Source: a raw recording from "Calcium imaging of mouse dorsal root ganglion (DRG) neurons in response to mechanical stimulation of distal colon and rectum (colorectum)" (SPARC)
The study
The authors keep mouse colorectum, spinal nerves and dorsal root ganglia (DRG) connected ex vivo in warm Krebs solution, stimulate the colorectum mechanically and then chemically, and image which DRG neurons respond and where they lie.

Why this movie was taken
It is one of many recordings collected to survey ganglia from T12 to S1; nobody chose it for what it shows. It films the T13 ganglion of a male mouse (17.2 weeks, saline group). VGLUT2 sensory neurons express GCaMP6f (brighter when calcium rises); only a small share of a ganglion's neurons serve the colon. The stimulus, read from the file name, is probably graded distension (15 to 60 mmHg); onset times are not recorded. Top: widefield fluorescence, reduced in size. Bottom: the same field aligned, showing each spot's rise over its baseline relative to its surroundings (black none, white 4%), lightly smoothed; it hides field-wide changes, and movement, focus shifts or debris can light it up. 175 frames cover about 35 s (timed from this mouse's other recordings); one frame in 12 was kept, so brief events can be missed. Scale not recorded.

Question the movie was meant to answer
Do any neurons in this ganglion change their calcium signal during the recording, and if so which, when and how?

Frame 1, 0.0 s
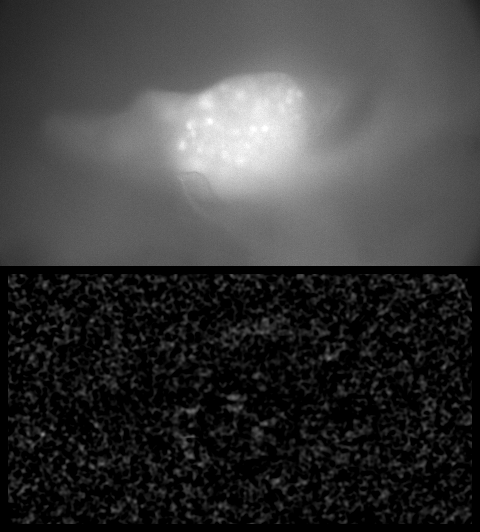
The T13 dorsal root ganglion holds the cell bodies of pseudounipolar sensory neurons, each with one axon branch running out to the periphery and another toward the spinal cord. From other work, colonic afferents at this level travel in the splanchnic nerves and many are high-threshold nociceptors (PMC12401814). Stretch of the gut wall opens mechanosensitive channels in their endings, and spikes that reach the soma open voltage-gated calcium channels, so GCaMP6f brightens within a fraction of a second and fades more slowly as calcium is cleared. Distension, if that is the stimulus here, would test which few neurons are colonic and at what pressure they fire; low- and high-threshold afferents should join at different steps.

At the start most of the ganglion appears quiet. Some two dozen VGLUT2 somata stand out from a diffuse glow of deeper, out-of-focus cells and neuropil, with paler nerve or root tissue continuing from the ganglion's ends. Their steady brightness does not show firing, since it probably mixes reporter level, resting calcium and depth. One compact, soma-sized patch in the lower middle is already raised above its baseline and could be a deeper neuron with raised calcium. The thin, paired streaks elsewhere are probably dust on the optics, seen because the tissue lies slightly off its usual position, so they say nothing about firing.

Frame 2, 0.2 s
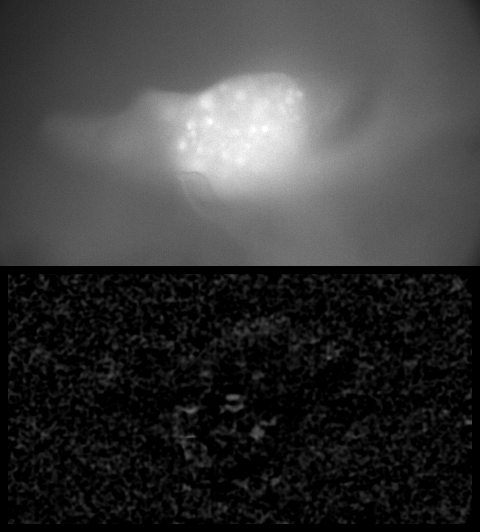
The ganglion is largely unchanged over these 0.2 s: no in-focus VGLUT2 soma has clearly gained calcium. The same somata stand out at much the same brightness, and the streaks near the ganglion's middle and along one end stay where they were, as marks on the optics would while the tissue keeps still.

The compact, soma-sized patch in the lower middle is the one signal worth following. It stays raised, now clearer because the background flicker has dropped, and only a faint pale disc lies beneath it, so it is probably a deeper neuron with slightly raised calcium, although a local focus change is possible. A spike burst should produce a quick climb and slower decay in one rounded cell, and two frames cannot show that. Silence elsewhere is expected if the gut has not yet been stretched, but the stimulus time is unknown.

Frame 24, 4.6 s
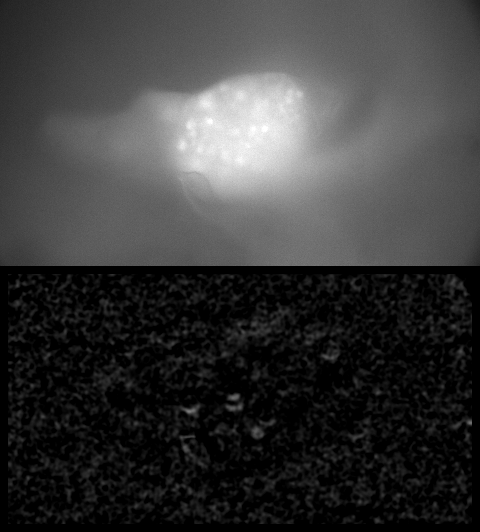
One probable neuron keeps its calcium raised while the rest of the ganglion stays quiet for another 4.4 s. The compact patch in the lower middle holds just under 2% above its baseline, as round and as wide as a soma, with no rise or fall. A single burst would have begun to decay by now, so a steady level would need ongoing low-rate firing or a lasting rise in resting calcium; a lasting focus offset is the rival.

No in-focus VGLUT2 soma shows the quick calcium climb and slower fall of a spike burst. The fine line and fan along the thin fold at the lower margin, perhaps sheath or connective tissue, and the streaks from marks on the optics all hold their strength, so the tissue is resting in one slightly offset position. The silence could mean the gut has not been stretched, that pressure is below threshold, or that few visible neurons here serve the colon.

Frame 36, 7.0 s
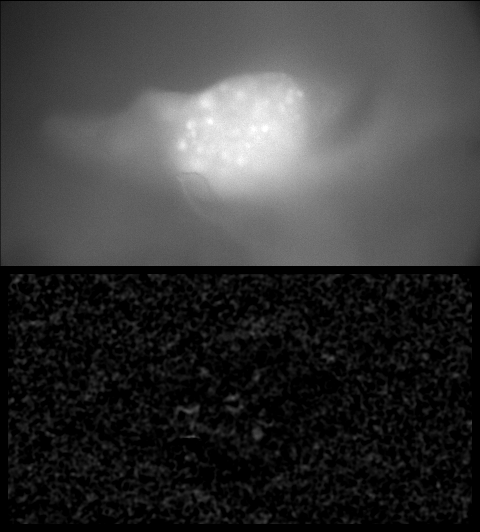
The ganglion is pulled to a new position at about 7.0 s, its first abrupt movement. Until 6.8 s it rests in one place; then the streaks from marks on the optics, the band along the upper margin and the fan on the lower fold all weaken within about 0.4 s. A step this sudden looks like a pull on the attached nerves, perhaps from the gut being stretched, rather than a slow drift.

No in-focus VGLUT2 soma makes the quick climb and slower fall of a spike burst with it. The compact patch in the lower middle barely changes as the tissue moves, which argues against displacement as its cause and favours a deeper neuron whose calcium is steadily raised. Because that cell was raised before the movement, its signal is not a response to whatever pulled the ganglion.

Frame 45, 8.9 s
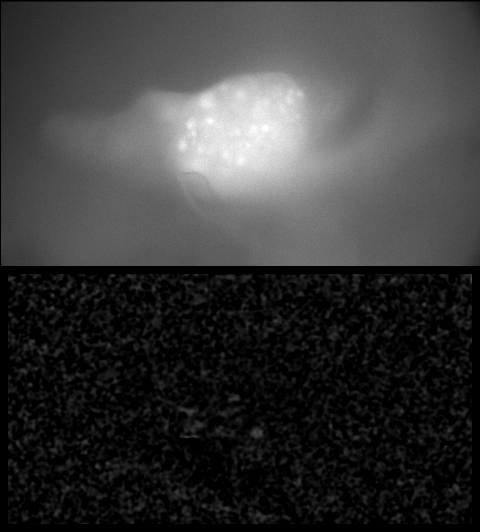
The ganglion stays in its new position through 8.9 s without a visible response. The shift that began at 7.0 s is complete within a few tenths of a second, and the weakened streaks and the line along the lower fold then change little, so something is holding the tissue off its rest position. No in-focus VGLUT2 soma shows the abrupt calcium rise of a spike burst.

The compact patch in the lower middle keeps about the same strength, near 1.7%, and is now the most distinct signal in the ganglion. A signal that neither shifts nor dims when the whole ganglion is displaced is better explained by a deeper neuron with steadily raised calcium, perhaps from ongoing firing, than by sideways movement. A local focus offset is less likely but not excluded.

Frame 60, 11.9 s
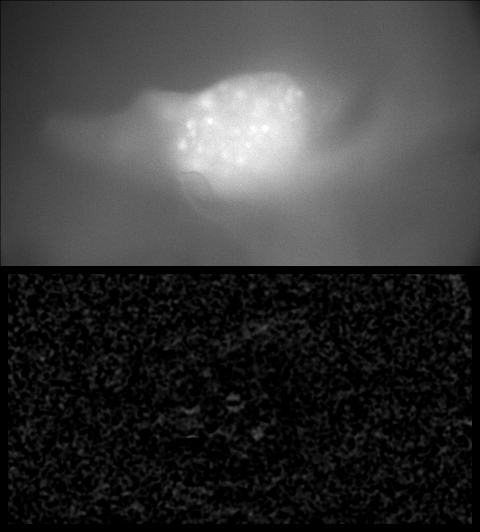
The ganglion swings back to its rest position at about 11.8 s, still without recruiting a neuron. It had been held off that position since 7.0 s, and the streaks from marks on the optics and the band along the upper margin, both present during the first 6.8 s, return as it does. A hold of about 4.8 s with abrupt edges matches the 5 s distension steps this kind of experiment uses (PMC6513768), so the gut was probably stretched and released, tugging the nerves; the pressure itself is not recorded.

No in-focus VGLUT2 soma brightened during the hold. The compact patch in the lower middle stayed near 1.7% throughout, as it was before the hold began. If this is a neuron, it was firing or otherwise loaded with calcium independently of this probable first step.

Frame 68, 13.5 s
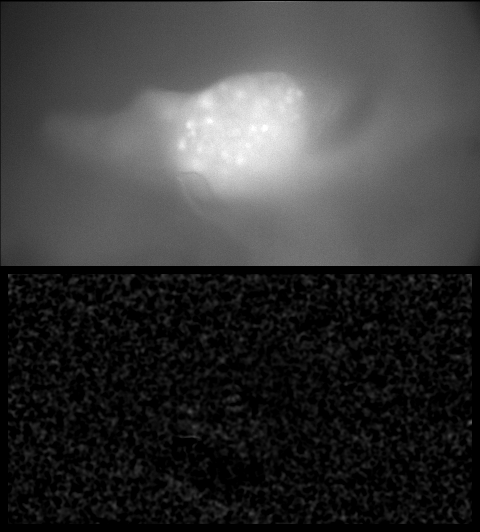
The one active neuron quiets. The lower-middle signal falls by about half, from 1.7% to 0.8%, between about 12.0 and 13.2 s, while the ganglion lies still in its rest position. A loss over roughly 1 s in unmoving tissue fits firing that slows or stops, with GCaMP6f dimming as calcium is cleared. The faint arc left beside the cell is one of the fixed marks on the optics and not a changed cell shape.

The fall begins just after the tissue swings back, so release of the gut could have contributed, but the cell was equally raised before the first movement. From about 13.3 s the ganglion is pulled again: the streaks and upper-margin band fade together by 13.5 s and the fold changes outline, as a second step would do. No in-focus VGLUT2 soma brightens.

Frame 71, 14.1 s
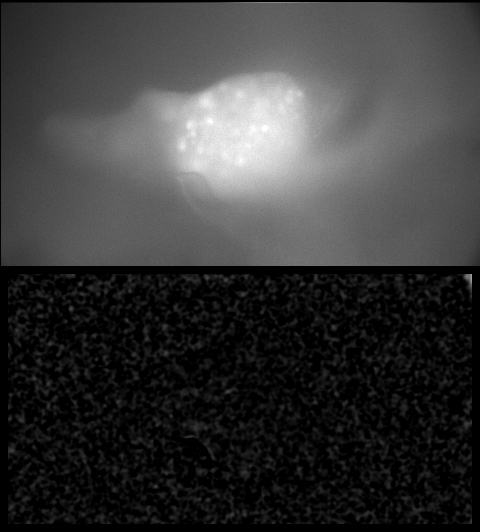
The T13 ganglion settles into its second held position by about 13.7 s and no VGLUT2 soma responds. It is now displaced farther than in the first hold, and the line on the lower fold lengthens from a short bar into an arc down the fold's flank. Loose sheath sliding or bending would change its outline this way; calcium filling a soma would not. A larger pull would fit a higher pressure, if these holds are distension steps.

The in-focus somata keep their contrast, so focus has not changed measurably. The lower-middle cell stays at its reduced level, near 0.8%, and the new pull does not drive it.

The brightening at the field's far corner lies well outside the ganglion and is not neuronal.

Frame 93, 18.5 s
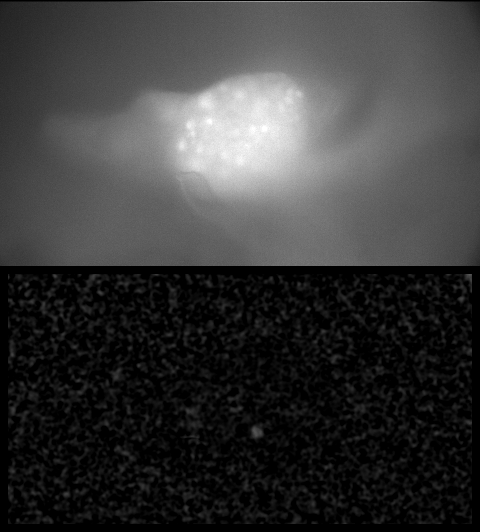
The same neuron becomes active again. Its lower-middle signal is lowest near 15.3 s, climbs through half its rise by about 16.2 s and peaks near 2.2% at about 18 s. It has the position and soma-sized round outline of the patch seen in the first 12 s, so this is a return of one cell's activity and not a new responder. A climb over 2-3 s suggests a spike train whose calcium builds up faster than it is cleared. The change of only a few percent would suit a deeper cell diluted by overlying glow.

The ganglion stays in its second held position from 13.7 to about 18.4 s, and the in-focus somata keep their contrast, so neither displacement nor focus explains the rise well. The climb starts about 2 s after the pull that set this position. A colonic afferent with a delayed onset could do that, but earlier activity without any pull makes ongoing, irregular firing at least as likely. No in-focus soma shows a comparable rise.

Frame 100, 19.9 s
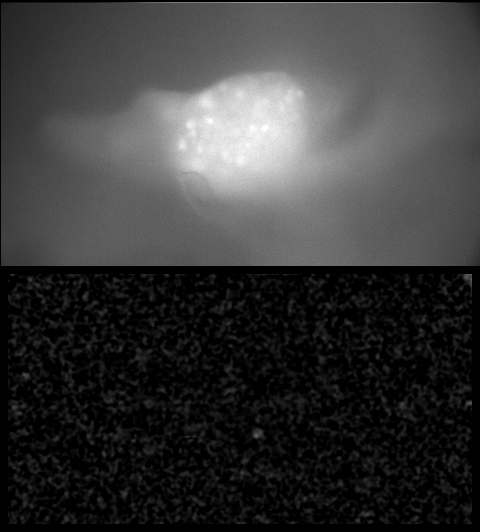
The active neuron stays bright while the ganglion moves back partway. Its lower-middle signal eases only slightly, from about 2.2% to 1.8%, and remains compact and in place, so firing probably continues at a similar or slightly lower rate.

The second hold ends at about 18.5 s after some 5 s. The tissue returns only partway toward its first rest position, and for about 1.3 s the streaks from marks on the optics and the thin line on the lower fold strengthen again, fading by 19.9 s as the tissue moves once more. The cell keeps firing through this release, so it does not behave like an afferent driven by stretch alone. No other VGLUT2 soma shows a convincing rise.

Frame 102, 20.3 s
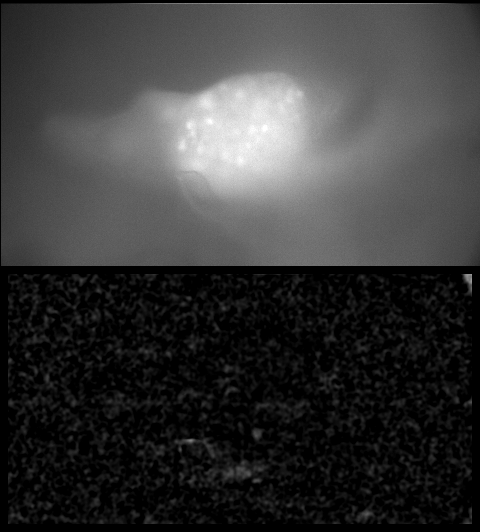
The T13 ganglion is pulled a third time at about 20.0 s and recruits no clear neuron by 20.3 s. This pull comes about 6.5 s after the second, which itself came 6.5 s after the first, and it carries the tissue farther. That regular rhythm fits 5 s distension steps with short pauses better than random bath movement.

The lower fold, almost invisible at 19.9 s, appears at 20.1 s as an arc over its crest and down its flank. A diffuse glow rises with it along the ganglion's lower margin. The glow is broader than a soma, has no rounded outline and starts with the fold, so a shift of the ganglion's blurred edge explains it better than several deep neurons firing together.

The lower-middle neuron stays near 1.9% across the pull, so this probable step neither drives nor silences it at once.

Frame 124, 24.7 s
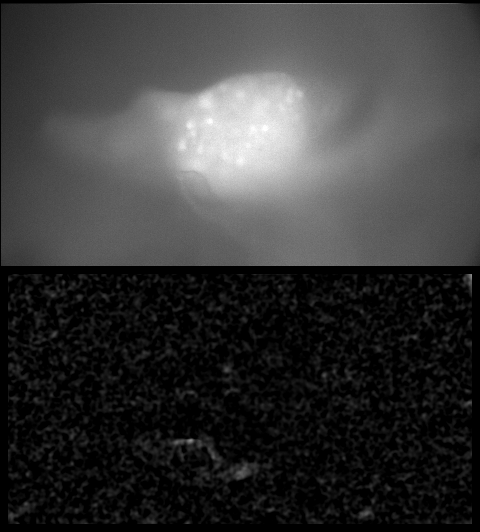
The active neuron shuts down while the ganglion is held in its third position. Its lower-middle signal stays near 1.9-2.0% until about 22.1 s, then falls to about half by 23.5 s and is close to lost by 24.7 s. The fold, lower-margin glow and tissue position are constant over this time, so displacement cannot explain the fall. A decline over 2-3 s is slower than GCaMP6f clearance after one burst, so firing probably tapered off. If a distension step was in progress, the cell fell silent in the middle of it, the opposite of a sustained stretch response.

A second, much weaker spot, roughly soma-sized, is raised by 0.6-0.9% in the upper middle of the ganglion. It has no paired edges and could be another deep neuron responding weakly, but its calcium signal is too small to be sure.

The lower-margin glow keeps pace with the adjoining fold and never rounds into a soma, so displacement still explains it best.

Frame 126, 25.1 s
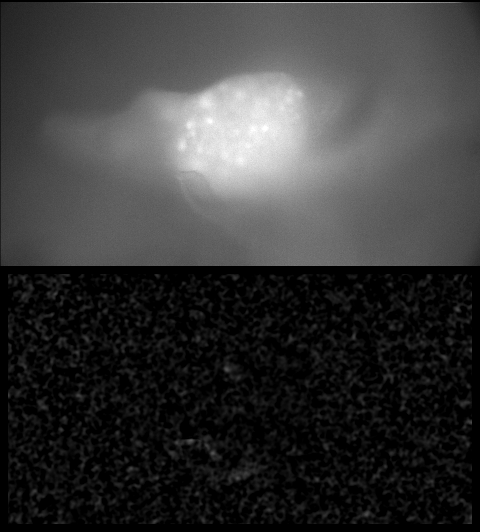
The ganglion is released from its third held position at about 24.9 s, after some 4.8 s. The fold line and the adjoining lower-margin glow hold through 24.9 s, then weaken together by 25.1 s. Separate deep neurons would be unlikely to lose calcium in step with a probably non-neuronal fold within 0.2 s, so this supports reading the glow as a displaced, blurred tissue edge.

The faint, roughly soma-sized spot in the upper middle stays in place in all three frames and does not disappear with the release. That argues against displacement and leaves a weakly active deep neuron possible, though it is barely above background. The lower-middle neuron is still losing its last few tenths of a percent, with no new transient.

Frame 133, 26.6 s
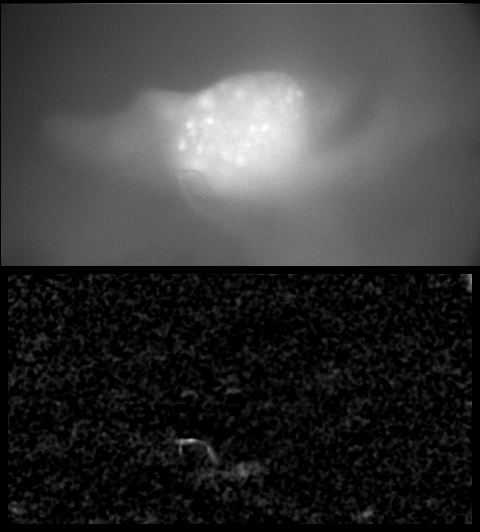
The ganglion is pulled a fourth time at about 26.5 s, again about 6.5 s after the previous pull, and recruits no neuron by 26.6 s. In the pause before it the lower fold and lower-margin glow nearly vanish by 25.7 s; they return together from 26.4 s, and at 26.6 s the fold shows as an arc over its crest and down both flanks. Four evenly spaced pulls match a four-step distension series (15-60 mmHg, 5 s each in related work, PMC6513768), so this is probably the highest pressure, although no pressure trace confirms it.

The thin arcs that appear with the pull near the ganglion's edge and middle come from marks on the optics and carry no neuronal meaning. The lower-middle neuron reaches baseline by about 25.7 s and does not answer the pull. The faint upper-middle spot fades into the background during the pause.

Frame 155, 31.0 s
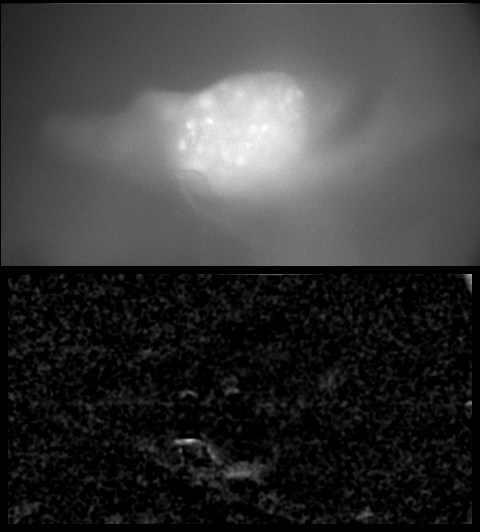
The T13 ganglion is held in its fourth position through 31.0 s and no neuron gives a convincing response. The lower fold and the adjoining lower-margin glow stay at full strength, stronger than in any earlier hold, which means the sheath is displaced most here. The glow broadens a little without rounding into a soma, and the in-focus VGLUT2 somata show no matching rise, so a held pull explains these signals better than tonic firing. If this is the highest distension step, the visible neurons of this ganglion are not recruited by it.

A faint diffuse patch lies just beyond the ganglion's far end, over nerve or root tissue. It has no soma shape, was also faintly present in the previous hold and probably reflects the same shift, though axonal calcium cannot be excluded.

The lower-middle neuron stays at baseline apart from a flicker of about 0.5% near 30.5 s, too small to count as a response.

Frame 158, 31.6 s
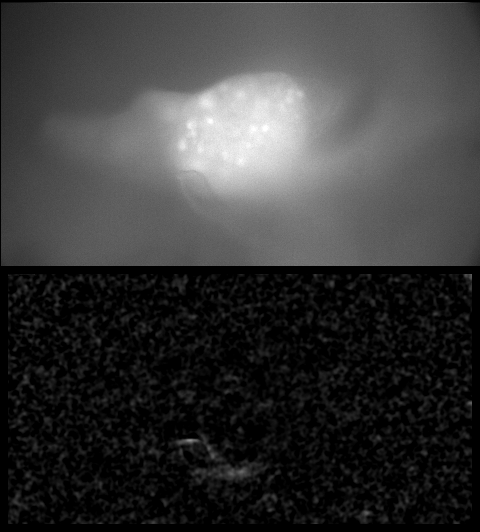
The ganglion is released from its fourth held position and recruits no neuron by 31.6 s. The movement starts at about 31.2 s, some 4.7 s after the pull, and is mostly complete by 31.6 s; the arcs from marks on the optics are lost as the tissue moves back. The release is partial, as after the second and third holds, so the tissue has crept away from where it began.

The diffuse patch over nerve or root tissue beyond the far end fades over the same frames, which makes axonal calcium there less likely. The lower fold and the adjoining lower-margin glow only dim. Loose sheath may be returning more slowly than the ganglion itself, or sitting in a slightly different position. The lower-middle neuron stays at baseline.

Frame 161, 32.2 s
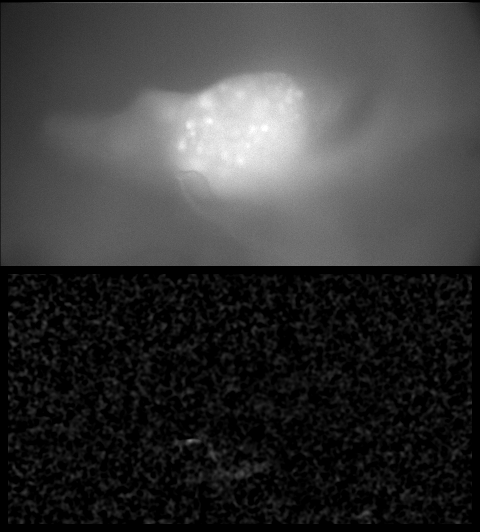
The sheath catches up with the ganglion, which recruits no neuron by 32.2 s. The lower fold and the adjoining lower-margin glow, which had only dimmed when the ganglion moved back, now fade together over about 0.6 s. The fold's arc shrinks to a short bar on its crest with a faint trace down one flank, and the glow thins to a weak smudge.

The glow has now strengthened and weakened with this probably non-neuronal fold several times, without rounding into a soma, so a displaced, blurred tissue edge explains it far better than deep neurons firing. The delay supports the suggestion that loose sheath returns more slowly than the ganglion, although a slight tilt or focus change could do the same.

The in-focus VGLUT2 somata keep much the same brightness, and the lower-middle neuron shows no new transient.

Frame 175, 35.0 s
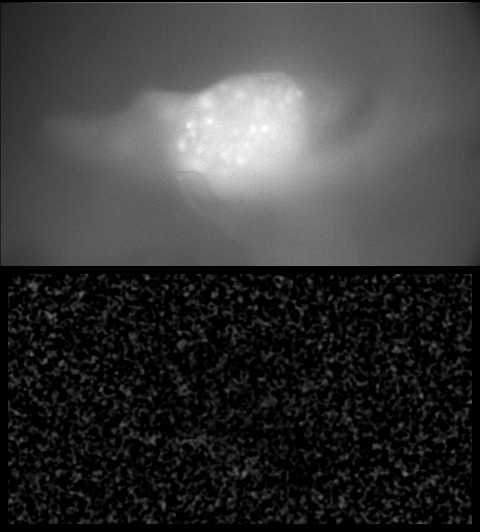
The T13 ganglion ends the recording quiet, with no fifth pull. Its position holds from 31.6 s, while the sheath-like fold at the lower margin keeps a weak arc, visible over its crest and flank at 32.6 and 34.6 s, with the adjoining glow faint throughout. Stronger background flicker in the last frame hides most of this remnant, and the scattered specks that appear with it extend well beyond the ganglion and are not neuronal firing.

The in-focus VGLUT2 somata keep much the same brightness, and the lower-middle neuron stays at baseline. Across 35 s that cell is the clearest active neuron: raised until about 12 s, reduced to about 15.5 s, raised again to about 22 s and silent from about 25.7 s. Its changes do not follow the four pulls at 7.0, 13.5, 20.0 and 26.5 s, so it was probably firing on its own rather than encoding pressure. The absence of step-locked responses would fit sparse colonic innervation, though weak responses in deep cells remain possible.

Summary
The T13 ganglion houses VGLUT2 sensory neurons whose spikes should open somatic calcium channels and brighten GCaMP6f. No in-focus soma changed beyond the small differences expected from tissue movement, so none visibly fired a strong burst.

One deeper, soma-sized cell in the lower middle did change. Its signal was about 1.8% above its final level until 12 s, fell to 0.8% by 13.2 s, climbed again from about 15.5 s to 2.2% at 18 s, held until about 22 s and was gone by about 25.7 s. Both episodes have the same centre and outline.

The ganglion was pulled to a new position four times, at about 7.0, 13.5, 20.0 and 26.5 s, and held for 4.7-5 s each time. The sheath-like fold and lower-margin glow follow these pulls. The thin arcs that come and go with them are fixed marks on the optics.

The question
Yes, probably one neuron changes its calcium signal, and it does so twice. Displacement explains it poorly: it barely changed at the 7.0 s pull, and its second rise and most of its final fall took place in still tissue. Focus drift is unlikely, because in-focus somata kept their contrast, and because the same cell brightened by nearly 3% at 20-26 s in a shear recording of this plane.

The four pulls give a probable stimulus clock. Their 6.5 s spacing and roughly 5 s holds match a 15, 30, 45 and 60 mmHg series of 5 s steps (PMC6513768), but no pressure trace confirms this. Two other distension recordings of this ganglion move about every 6.4 s, whereas two shear recordings show one longer offset. Against this clock, the neuron is active before the first step, rises about 2 s into the second, falls silent during the third and does not respond to the fourth. It therefore does not behave like a low- or high-threshold stretch afferent.

A second spot, in the upper middle, rose by only 0.6-0.9% around the third hold and was near background in the fourth. It is a weak candidate. Brief or deep responses may have been missed.

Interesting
1. The lower-middle neuron switches on and off over seconds, out of step with the pulls. Ongoing, irregular firing is the likeliest cause, and its target organ is unknown. Confidence that it is a real calcium change is fairly high; that it is spontaneous, moderate. Lidocaine on the nerve, which silences incoming firing and reveals true baseline calcium in other DRG imaging (PMC11017743), would show whether spikes from the periphery sustain it.

2. The ganglion's movement may record the stimulus. Gut stretch probably tugs the attached nerves at each step. Confidence in the four pulls is high, in their link to pressure moderate to high. Recording pressure with the images, and repeating the steps with the nerve slackened or cut, would test it.

3. After the fourth release the ganglion is back within about 0.4 s, while the fold and glow take roughly 1 s and leave a weak remnant. Loose sheath may relax more slowly than the ganglion, or the tissue may tilt. Confidence is low to moderate. A collagen label with fast volumetric imaging, before and after desheathing, would distinguish these.

